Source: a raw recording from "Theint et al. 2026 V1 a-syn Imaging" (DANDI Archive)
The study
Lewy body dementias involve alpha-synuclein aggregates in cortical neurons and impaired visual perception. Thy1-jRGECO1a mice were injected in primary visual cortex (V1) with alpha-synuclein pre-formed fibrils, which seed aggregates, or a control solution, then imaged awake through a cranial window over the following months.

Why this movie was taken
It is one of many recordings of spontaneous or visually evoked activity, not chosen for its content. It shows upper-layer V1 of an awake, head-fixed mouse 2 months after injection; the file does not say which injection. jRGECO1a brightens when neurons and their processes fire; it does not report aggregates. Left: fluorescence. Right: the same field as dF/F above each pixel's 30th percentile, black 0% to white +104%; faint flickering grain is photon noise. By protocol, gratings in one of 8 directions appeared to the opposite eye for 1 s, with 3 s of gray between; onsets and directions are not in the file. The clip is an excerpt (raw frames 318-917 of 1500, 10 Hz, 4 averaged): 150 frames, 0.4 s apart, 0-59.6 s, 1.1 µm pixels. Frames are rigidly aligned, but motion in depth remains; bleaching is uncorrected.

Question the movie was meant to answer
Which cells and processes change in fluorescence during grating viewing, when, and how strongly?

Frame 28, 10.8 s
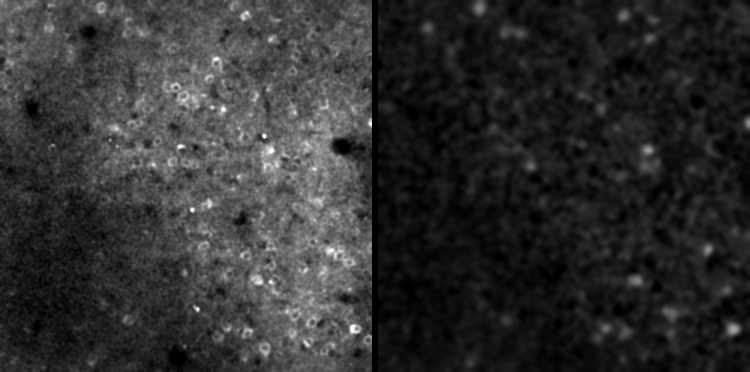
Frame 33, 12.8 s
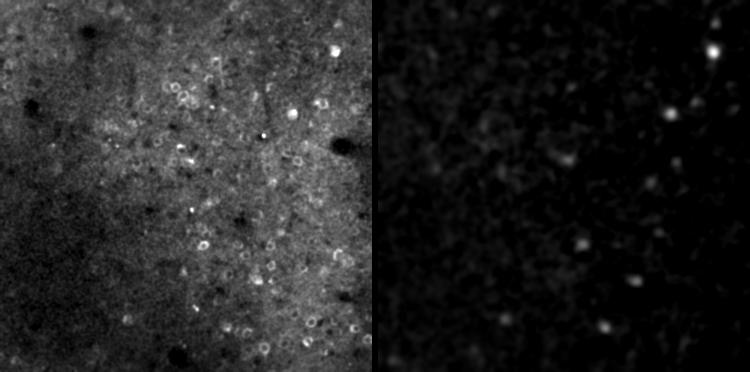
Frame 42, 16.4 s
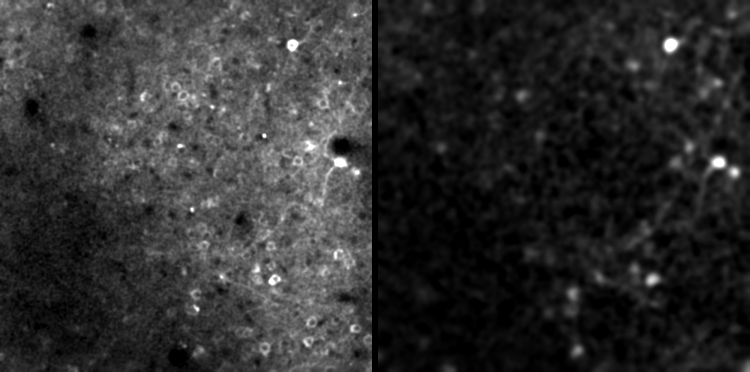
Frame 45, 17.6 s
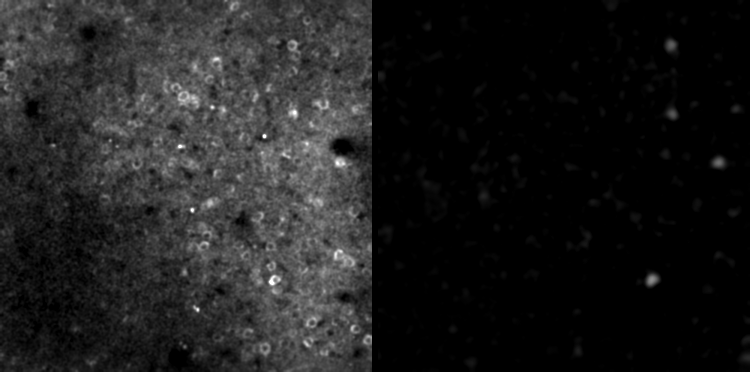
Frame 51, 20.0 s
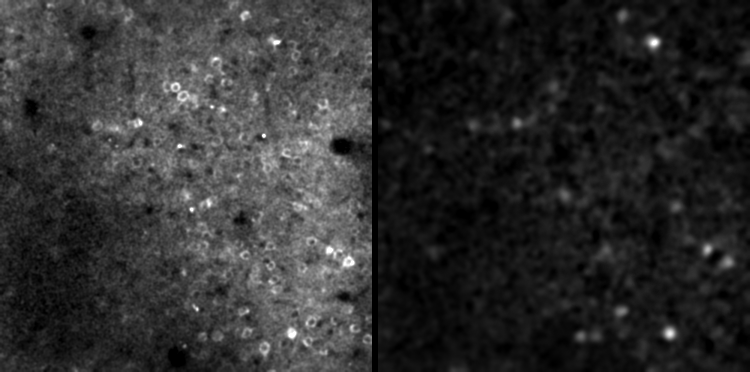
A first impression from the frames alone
A neuron active almost only late in the presumed gray interval. Seen in the contact-sheet frames: the same small spot is raised at 10.8, 11.6, 20.0, 28.0, 44.0, 50.8, 59.2 and 59.6 s, all about 2.6 to 3.8 s after presumed onsets. It is not clearly raised in the grating frames shown (4.8, 8.8, 16.4, 16.8, 20.4, 28.4, 40.8, 49.2 s). It fires across several directions and does not need a 32 s repeat. Inference: its firing may track time since the last grating, through release from stimulus suppression, a slow rebound or expectation of the next onset. The notes treat such firing as generic spontaneous activity. Limits: gray fills 75% of the time and only about a third of the frames are shown.

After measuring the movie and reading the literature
A visual-cortex cell active just before each grating
One neuron in mouse visual cortex brightened late in the gray pause before the next striped image in 10 of 15 cycles and went quiet as that image appeared; the cause is untested, but similar cells that recover after being inhibited by a stimulus are already known.

Three needed tests could not be run or went against the reading. Grating onsets are not in the file, so 'gray' rests on inference. The gaps are fixed, so elapsed time and expectation cannot be separated. And the dip below mid-gray that suppression should leave was looked for and not resolved.

What is seen is solid but small. One spot brightens in the late part of 10 of 15 four-second cycles. It is raised in all the reader's frames and at or near baseline in the grating frames. Of 24 bright frames, 23 lie in the last 1.2 s of the cycle plus the first 0.4 s bin. None of 20,000 jittered surrogates matched the locking. Image shift, sharpness, static puncta and adjacent cells do not follow it, and it remains without neuropil subtraction.

Could processing have made it? Averaging four frames blurs timing to 0.4 s, so a fast onset and a ramp are hard to tell apart, but it cannot create 4 s locking in one cell. Rigid alignment and the percentile baseline act on all cells alike, and the same processing gives 1-4 locked cells in grating-free movies against 51-124 with gratings. Excerpting to 60 s limits the count to 15 cycles and leaves only 6 pairs for the 32 s repeat.

The clock is supported by the population. Events that repeat at 32 s, as a fixed direction sequence would give, fall in a 1.2 s stretch of the cycle, and this cell's activity precedes it. If that stretch were instead grating offset, the cell would be an ordinary responder; this is less likely but open.

Similar cells number 8 of 281 here, 3 of 283 and 2 of 292 (marginal) in two other grating movies, 0 of 259 in a third, and 0 of 603 without gratings. The claim covers these 13 cells, no wider group.

The cell's amplitude repeats at 32 s (r=0.78, p=0.035, six pairs), which would contradict the reader's 'does not need a 32 s repeat'. But 36 s gives -0.87 on five pairs and the late cells as a group show no 32 s effect, so I treat it as a hint.

The likeliest account is a stimulus-inhibited neuron that ramps back up, a class already described in nearby visual cortex, where jittered gaps argued for recovery, not prediction (PMC13496207). Grating-inactivated and interstimulus V1 neurons are also known (PMC11015011). What is left as new is one more V1 example over a 3 s gap. The injection is unstated, so nothing follows about alpha-synuclein. The source paper could not be opened.

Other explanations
1. Wrong clock: this is an ordinary ON response and the main population gives OFF responses. About 10%. For: onsets are not in the file; active for about 1-1.5 s; the 32 s pattern would then be direction tuning; no suppression dip seen. Against: the far more numerous reproducible, direction-like responses would have to be OFF responses, and the cell's onsets scatter by about 0.8 s. Needs the stimulus log.

2. Expectation of the next onset. About 8%. Not separable from elapsed time at a fixed interval; PMC13496207 tested similar cells with jittered gaps and rejected it. Needs jittered gaps.

3. Direction-dependent delayed after-response. About 9%. For: r=0.78, p=0.035. Against: 6 pairs, an equally extreme -0.87 at 36 s (5 pairs), and mean residual 0.07 at 32 s over the 8 late cells.

4. Stimulus-locked arousal, eye or body movement. About 5%; not testable, no such records.

5. Depth motion, neuropil or neighbour light. Below 3%; controls in checks.

6. Generic spontaneous firing. Below 1%; jitter null and grating-free movies.

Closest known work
Nearest, opened: PMC13496207. Two-photon imaging of medial visual (PM) and parietal cortex in passive mice, gratings with tones and gray gaps; 17-24% of visual excitatory neurons in the three main paradigms are stimulus-inhibited and ramp up until the next stimulus, read as relaxation carrying elapsed time, not prediction. Same: phase of activity, passive viewing, repeated gaps. Differs: V1, jRGECO1a, 1 s drifting gratings, 3 s gaps. Left as new: one more example with a longer gap, plus a weak hint of direction dependence.

PMC11015011 (opened): mouse V1 layer 2/3 with drifting gratings; neurons inactivated by gratings and an 'interstim' class. Differs: ensembles, with no timing within the gap in the passages read.

PMC4537103 (opened): orientation-selective V1 late response peaking 0.4-2 s after brief flashes. Differs: late LFP activity not evident after flashes over 200 ms, and it accompanies an early response.

PMC7043888 (search result only): experience-dependent VIP dynamics in visual cortex.

PMC12094227 (search result only): visual cortex firing ramps between images and through omissions.

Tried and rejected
Light leak as a clock: dark vessel pixels are 41-87% clipped at the display floor, so unusable. Late-population count from Fourier phase alone (39 'late' cells in main): too loose, because neuropil also ramps; replaced by a windowed test at three neuropil coefficients with a jitter null. That test at other anchor phases finds up to 17 cells in main and 33 in rec_16235978, mostly ordinary grating-phase cells, so it detects visible cases. Suppression dip: not detected. Shared 32 s modulation across late cells: not found. Field motion: rejected.

